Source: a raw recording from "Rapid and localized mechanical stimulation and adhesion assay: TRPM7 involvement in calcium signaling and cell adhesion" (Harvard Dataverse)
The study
The authors vibrate the soft gel beside human umbilical vein endothelial cells (HUVECs) with a glass probe and record intracellular calcium. One series varies the gel coating (full fibronectin, 5% fibronectin without crosslinker, or none); another compares TRPM7 siRNA with non-targeting siRNA.

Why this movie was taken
It is one of many recordings in the coating series, from the untreated condition (no crosslinker, no fibronectin; no siRNA, from the file name), and was not selected for what it shows. Gel about 20 kPa, 37 °C. Left: DIC. Right: same field, YPet/ECFP ratio of the Cameleon calcium FRET sensor (higher = more calcium), log colour scale: blue ≤1.5, cyan 2.0, green 2.7, yellow 3.7, red ≥5. Brightness follows sensor fluorescence; colour in dim areas is unreliable. 40x widefield, pixel size not recorded (about 0.4 µm, inferred). 16 unevenly spaced frames, at 0, 30, 60, 90, 120, 199, 203, 212, 222, 232, 241, 251, 281, 311, 341 and 371 s. The stimulus falls in the gap between frames 5 and 6: probe set on the gel about 6 µm from the cell edge, vibrated briefly (about 207 Hz), then lifted. The vibration is not filmed and the probe position is not logged. Fluorescence smoothed and background-subtracted; no bleach or drift correction.

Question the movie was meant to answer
Does the calcium ratio of a cell on uncoated gel differ before and after the vibration, and if so when and where?

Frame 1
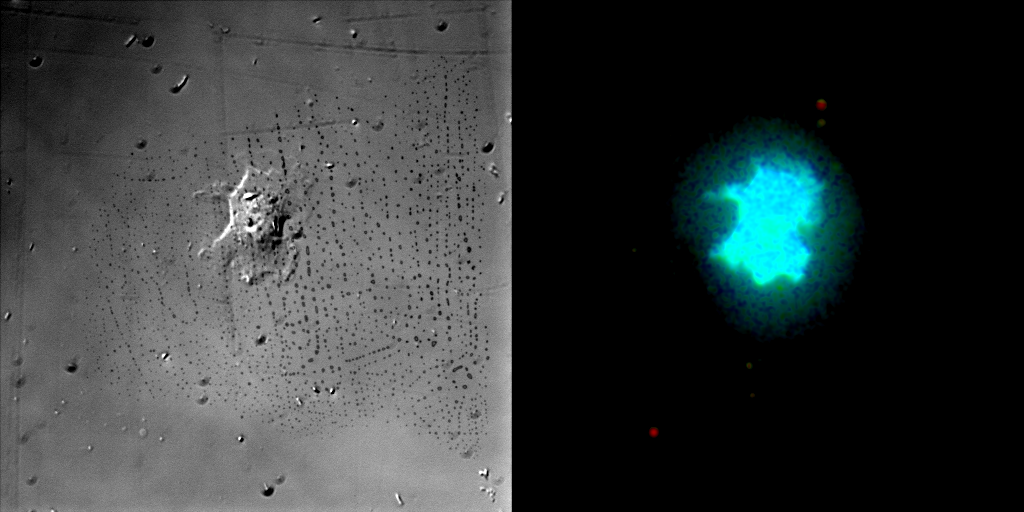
A single HUVEC is resting at low calcium on a soft gel given neither fibronectin nor crosslinker. Endothelial cells normally keep cytosolic calcium near 100 nM by pumping it out across the plasma membrane and into the ER, so opening mechanosensitive channels such as TRPM7, or releasing ER stores through IP3 receptors, can raise it within seconds. Cameleon reports this because calcium-bound calmodulin folds onto its M13 peptide, bringing ECFP and YPet closer and raising FRET.

The vibration will reach the cell through the gel, so its effect should depend on how firmly integrins and the actomyosin cortex are coupled to that gel. Without the coating, this link is probably weaker, although adsorbed serum proteins or fibronectin made by the cell itself could still anchor it. The cell does have some hold: it is spread, with a thick, granular centre, thin ragged margins, and a concave edge strung between two pointed extensions, a shape that suggests contractile tension between attachment points.

The ratio is about 2 throughout the cell, with no hot spot or wave. Slightly higher values in the centre and lower half are too small to call a calcium gradient, and the dim surrounding halo is out-of-focus light. One frame cannot establish how stable this baseline is.

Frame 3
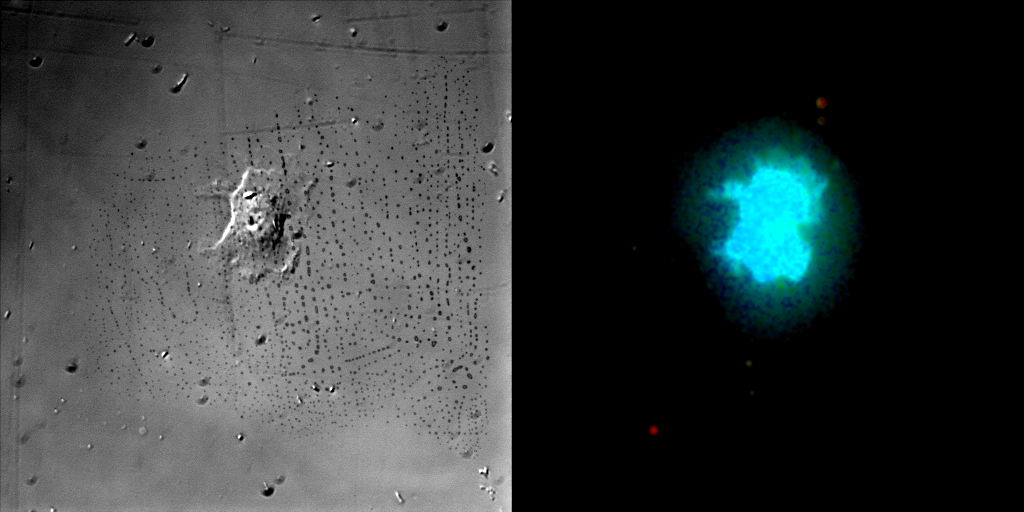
The cell is keeping its calcium low before stimulation while its edge keeps remodelling, so actomyosin and actin turnover appear active without any detectable calcium spike. By the recording schedule this third frame is at 60 s. The Cameleon ratio falls slightly, from about 2 to just under it, mostly over the first interval, and then levels off. The slightly higher values in the lower half fade too, so they were not a standing gradient. The cell may have been clearing a little residual calcium through its membrane and ER pumps, but faster bleaching of YPet than ECFP or a small focus change could lower the ratio equally well.

The lower-left lobe has drawn inward and become blunter, while the opposite upper corner now ends in a fine point. The main concave edge holds. This probably reflects weak, short-lived adhesions giving way to cortical tension in places while others persist, as expected on uncoated gel, although adhesions are not labelled here.

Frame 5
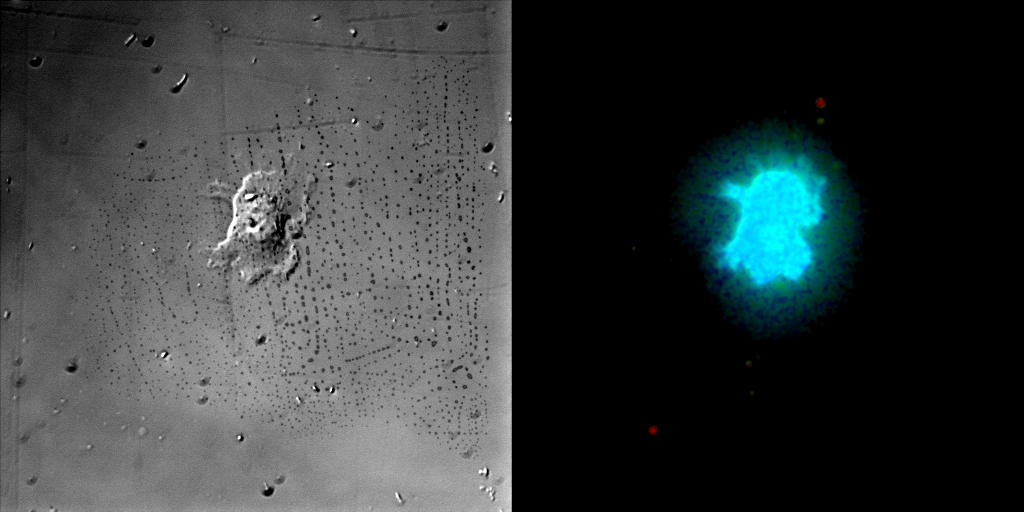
The cell reaches the end of its baseline with calcium still low and no spontaneous spike, but before any vibration its upper-left side has begun to withdraw. By the schedule this fifth frame is at 120 s, the last before the vibration. The Cameleon ratio stays just under 2 throughout the cell, with a further fall of about 1% that bleaching or focus could explain, so pumping and leak appear close to balance at this sampling. Brief transients between the 30 s samples could have been missed.

Between 90 and 120 s the thick upper margin draws in by roughly 1–1.5 µm and the tip of the upper-left extension by about 2 µm, after little movement of that margin earlier. Myosin-driven tension is probably pulling this side off weak adhesions, without a detectable calcium rise. Elsewhere the edge is ruffling: the thin lower-left tip becomes a broader, folded lobe, although its outer end does not regain its first position, and the margin beside the upper-right point fills out. Rac- and Arp2/3-driven actin growth probably pushes out lamellipodia there that fold back as ruffles where adhesion is weak.

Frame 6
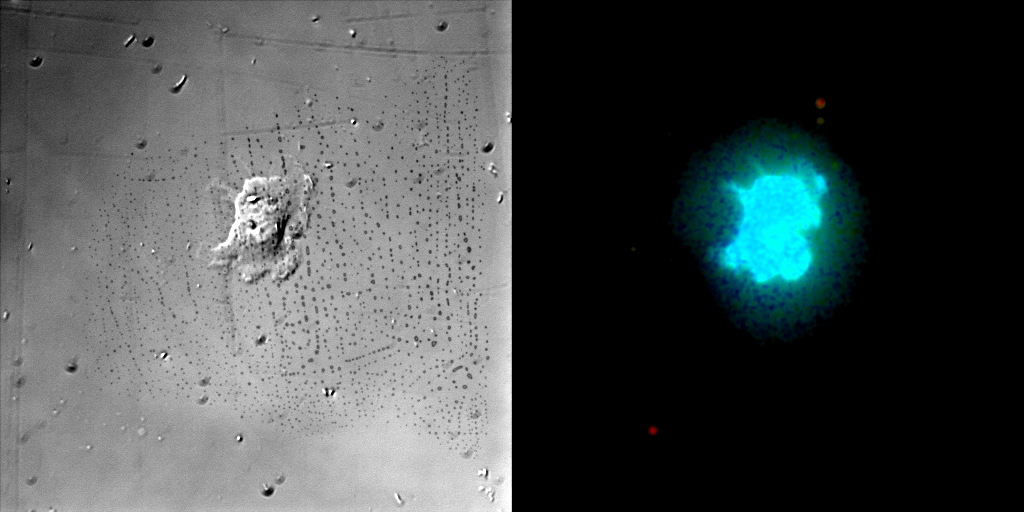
By the schedule this sixth frame is at 199 s, the first after the vibration, and the cell shows no clear calcium response while the withdrawal of its upper-left side has continued. The Cameleon ratio goes from about 1.96 to 1.98, nearly evenly and with no hot spot at any edge. That 1% step stays within the range of the baseline samples from 30 to 120 s and does not regain the starting level, so focus or scatter could produce it. A rise of ordinary duration should have been caught: another cell on uncoated gel from the same dish, recorded the same way, was about 8% up in its first frame and took roughly 20–25 s to settle. A briefer peak could still have passed in the 79 s gap.

The upper margin has drawn in by about 2 µm and the concave edge by about 1 µm, while the upper-left extension has thinned to a spike. The upper-right margin has instead pushed out and gathered into a compact knob, so the cell is shifting its mass as well as contracting. Myosin II tension probably drags the upper-left side off slipping adhesions, leaving thin strands behind. This was under way before the vibration, and its average rate over the gap is no faster than in the preceding 30 s, so neither vibration nor calcium–calmodulin is needed to explain it. The general brightening of the transmitted-light image is not a cell response.

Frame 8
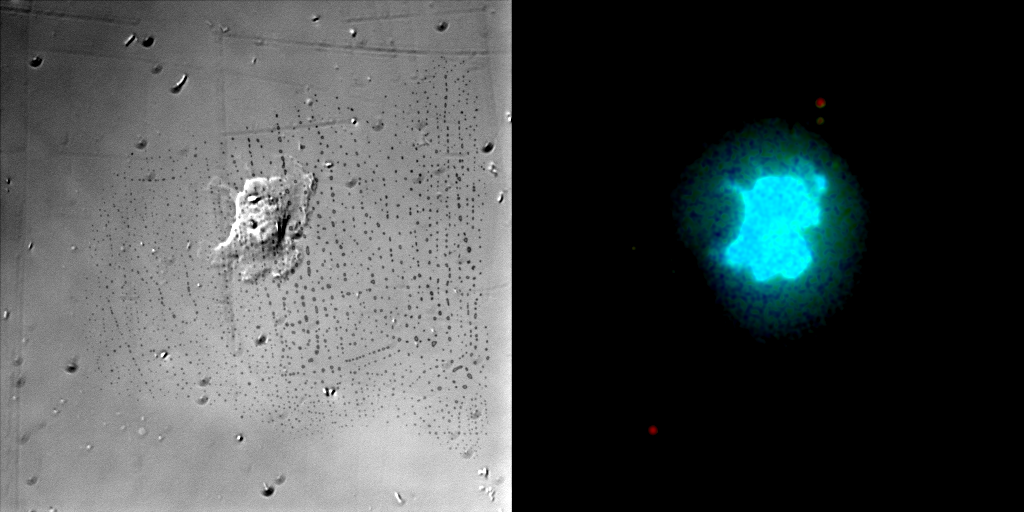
The cell shows no sustained calcium response, and the small step seen just after the vibration is already lost within 4 s. By the schedule this eighth frame is at 212 s, only 13 s after the previous note's frame. The Cameleon ratio is about 1.97 at 203 s and 1.98 at 212 s, with no wave or edge hot spot. A fall and partial return of well under 1% is sample-to-sample scatter rather than the smooth decay expected as PMCA and SERCA pumps clear a calcium load. A larger, brief peak in the unrecorded gap remains possible.

The shape barely changes: the upper margin, the concave edge and the tip of the upper-left spike all stay within about half a micrometre, and the upper-right knob persists. The withdrawal of the upper-left side has therefore paused for these seconds, and the remaining attachments seem to balance cortical tension. With calcium near baseline, ongoing Rho-kinase activity probably suffices to maintain that tension.

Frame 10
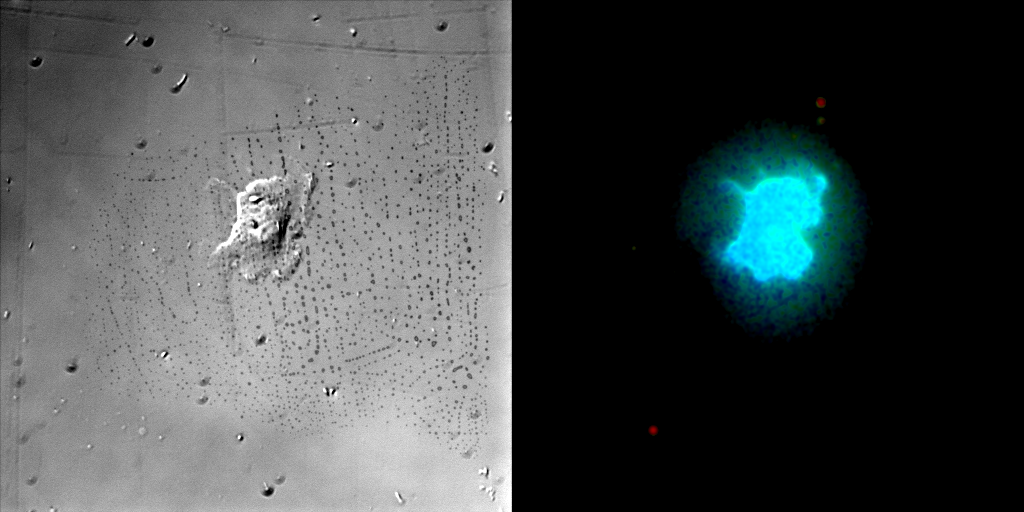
The cell remains at baseline calcium while its upper-left side starts to withdraw again, so the vibration has not set off a delayed or oscillating response so far. By the schedule this tenth frame is at 232 s, 20 s after the previous note's frame. The Cameleon ratio holds just under 2, a little lower on the left than on the right by about 2%, no larger than earlier unevenness, so calcium entry and pumping appear balanced.

The thick shoulder of the upper margin nearest the upper-left spike recedes by 1–3 µm, while the rest of that margin moves little. The spike itself loses its broad root and becomes a thin, curved strand whose outer end stays in place. Cortical tension is probably drawing cytoplasm out of this corner while the tip remains anchored, as expected of a retraction fibre. The lower-left lobe holds its position with only fine changes in outline. The concave edge also persists, suggesting tension is still held there.

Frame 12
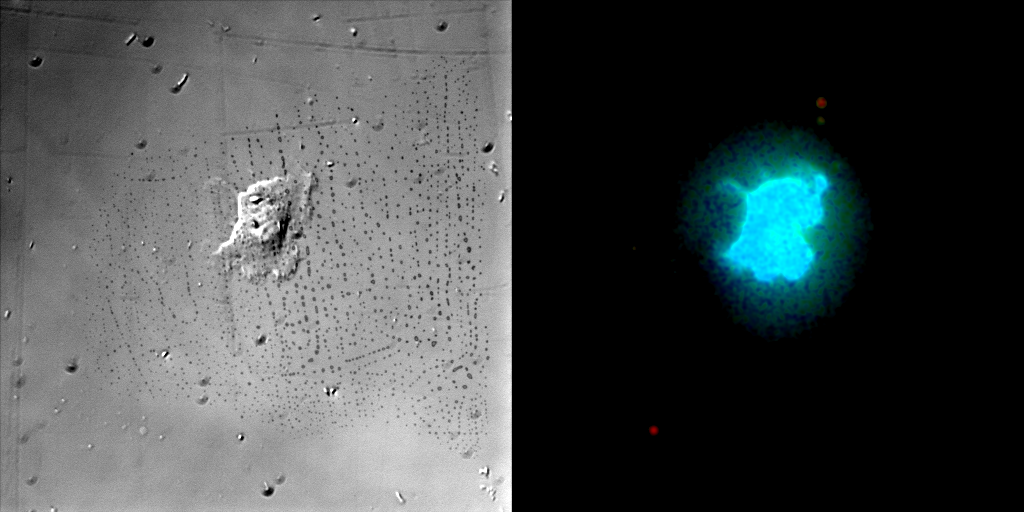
The cell stays at baseline calcium, with no late rise, as its upper margin keeps withdrawing. By the schedule this twelfth frame is at 251 s, 19 s after the previous note's frame. The Cameleon ratio slips by under 1%, to about 1.96, equally in the upper and lower halves and slightly lower along the left side than the right; bleaching, focus or scatter could produce this. In endothelial cells, strong emptying of ER stores opens STIM1–Orai1 entry (PMC5316956), which can keep calcium raised after the first release. No such plateau is visible here, which argues against large, lasting store depletion during the unrecorded gap but cannot exclude a brief influx already cleared by pumps.

The upper margin recedes by about another 1–2 µm next to the upper-left corner, straightening as it goes. The curved strand keeps its outer end in place, the lower-left tip and the concave edge move by less than half a micrometre, and the upper-right knob is slightly more distinct. Tension therefore still outweighs adhesion along the upper side, while the remaining attachments, probably few and weak, hold elsewhere without a detectable calcium signal.

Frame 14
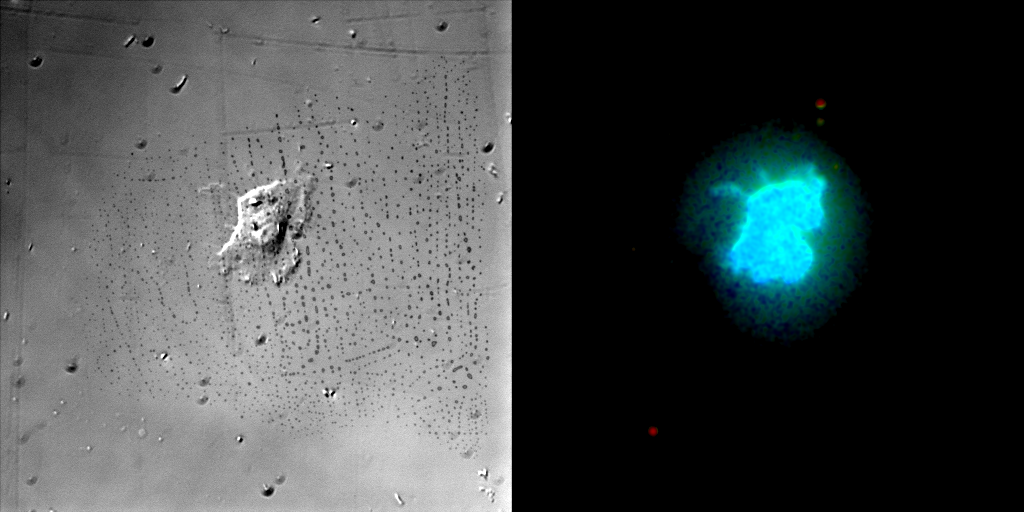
The cell keeps its calcium near baseline while its edge reorganises more than in the previous minute. By the schedule this fourteenth frame is at 311 s, 60 s after the previous note's frame. The Cameleon ratio rises by about 1%, to 1.98, at 281 s and is back near 1.96 at 311 s. This rise is as large as the one found just after the vibration but comes more than a minute later, so excursions of this size occur without the stimulus. At 311 s the lower-left part reads lowest and a thin band along the upper margin highest, a rim effect that a small misalignment between the two fluorescence channels could produce.

The upper margin recedes by another 2 µm or so and straightens. A short spike on it, already present before this interval, now stands farther from the body, and a small new spike is left on the concave edge. Both look like retraction fibres exposed as the body withdraws. The upper-left strand behaves differently: its outer end advances by roughly 2–3 µm and broadens even as the body behind it retreats, so actin polymerisation is probably rebuilding a small protrusion along it. The upper-right knob merges into a ragged corner, and the lower-left tip becomes blunter.

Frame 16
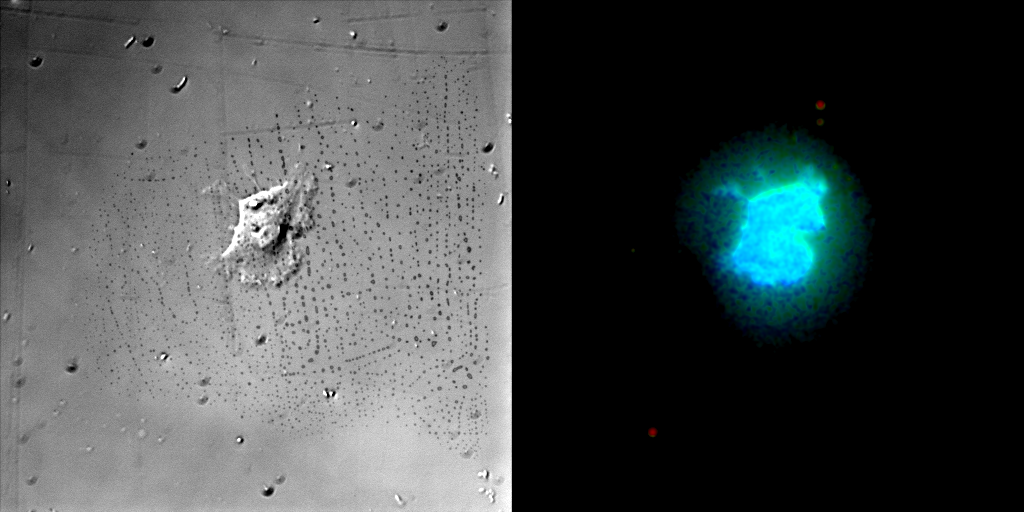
The cell ends the recording at baseline calcium, after a last large withdrawal of its upper margin. The final interval runs from 311 to 371 s by the schedule. The Cameleon ratio stays between 1.96 and 1.98, fairly even at 341 s, then lowest in the lower-left lobe and highest in a thin band along the upper margin at 371 s. Rim differences like these, which also appeared in the opposite sense at 0 s, are not a convincing calcium gradient.

Between 311 and 341 s the upper margin recedes by about 2–3 µm into a straight edge, lengthening the thin spike left outside it, and the right-hand lamella folds into a lobed ruffle. In the last 30 s the upper margin stops. The outer end of the upper-left strand then draws back by about 1 µm and becomes less distinct, though defocus may add to its fading. Cortical tension is probably drawing in poorly held margin in bouts beside points that still grip.

Across the movie, the 1% step at 199 s is gone by 203 s and no larger than the later one at 281 s, so no calcium response to the vibration is resolved. Poor integrin coupling could explain this: in mesenchymal stem cells, pulling fibronectin-coated beads evokes calcium oscillations and pulling albumin-coated beads does not (PMC4337650). Yet another uncoated cell from this dish did respond, so the missing coating alone may not decide it.

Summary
This HUVEC balances calcium entry and leak against pumping, while actin growth and probably myosin tension remodel edges held by attachments to uncoated gel. Stretch transmitted through adhesions can open channels or trigger ER release, which Cameleon would report as a higher ratio.

By the recording schedule, the ratio drifts from about 2.01 at 0 s to 1.96 at 120 s without a spike. After the vibration it is about 1.98 at 199 s and 1.97 at 203 s, and it stays between 1.96 and 1.98 to 371 s, with no wave, plateau or oscillation. The cell's shape changes far more. Its upper-left side begins to withdraw between 90 and 120 s, before the vibration, continues across the gap, pauses from 199 to 212 s, then recedes further to 341 s and stops. In all, the upper margin retreats by roughly 8–11 µm and the concave edge by about 4 µm, while the upper-right margin gathers into a knob and the right side advances and ruffles. Thin strands stay behind where the body has withdrawn. Contraction and edge remodelling therefore proceed without a detectable calcium rise.

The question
The movie answers this largely in the negative: the ratio shows no difference before and after vibration that exceeds its own scatter. The step from 120 to 199 s is about 1%, has no local origin, stays within the 30–120 s range, is lost by 203 s, and is matched by an equal excursion at 281 s. Frames from 203 to 371 s make a sustained or late response unlikely. A response of ordinary length should have been seen, because another uncoated cell from the same dish was about 8% up in its first frame and needed roughly 20–25 s to settle. The 79 s gap could still hide a briefer peak. The movie cannot show how strongly the gel moved, and since that other uncoated cell responded, the missing coating alone may not explain this cell's silence.

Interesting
First, the upper-left side withdraws in bouts, starting before the vibration and without raised calcium. Adhesions may be slipping under Rho-kinase-driven tension. The movement and its early start are clear; the cause is uncertain. Filming through sham and real stimulation, with a ROCK inhibitor and traction-force imaging, would test this.

Second, the concave edge keeps its form between the upper-left and lower-left attachments although it moves slowly inward. A contractile actin arc could span them; in other cells such inward-bent arcs line the contour between adhesive sites (PMC8391736). Its persistence is fairly sure, the structure here a guess. LifeAct and paxillin imaging, then laser cutting of the arc, would test it.

Third, the outer end of the upper-left extension draws in by about 6 µm up to 199 s, then grows back out by roughly 3 µm by 311 s while the body behind it retreats. A retraction fibre may be reused as a track for protrusion. The re-extension appears in both image channels, but focus could add to it, so confidence is moderate. Confocal z-stacks with membrane and actin markers, plus Arp2/3 or formin inhibition, would test this.

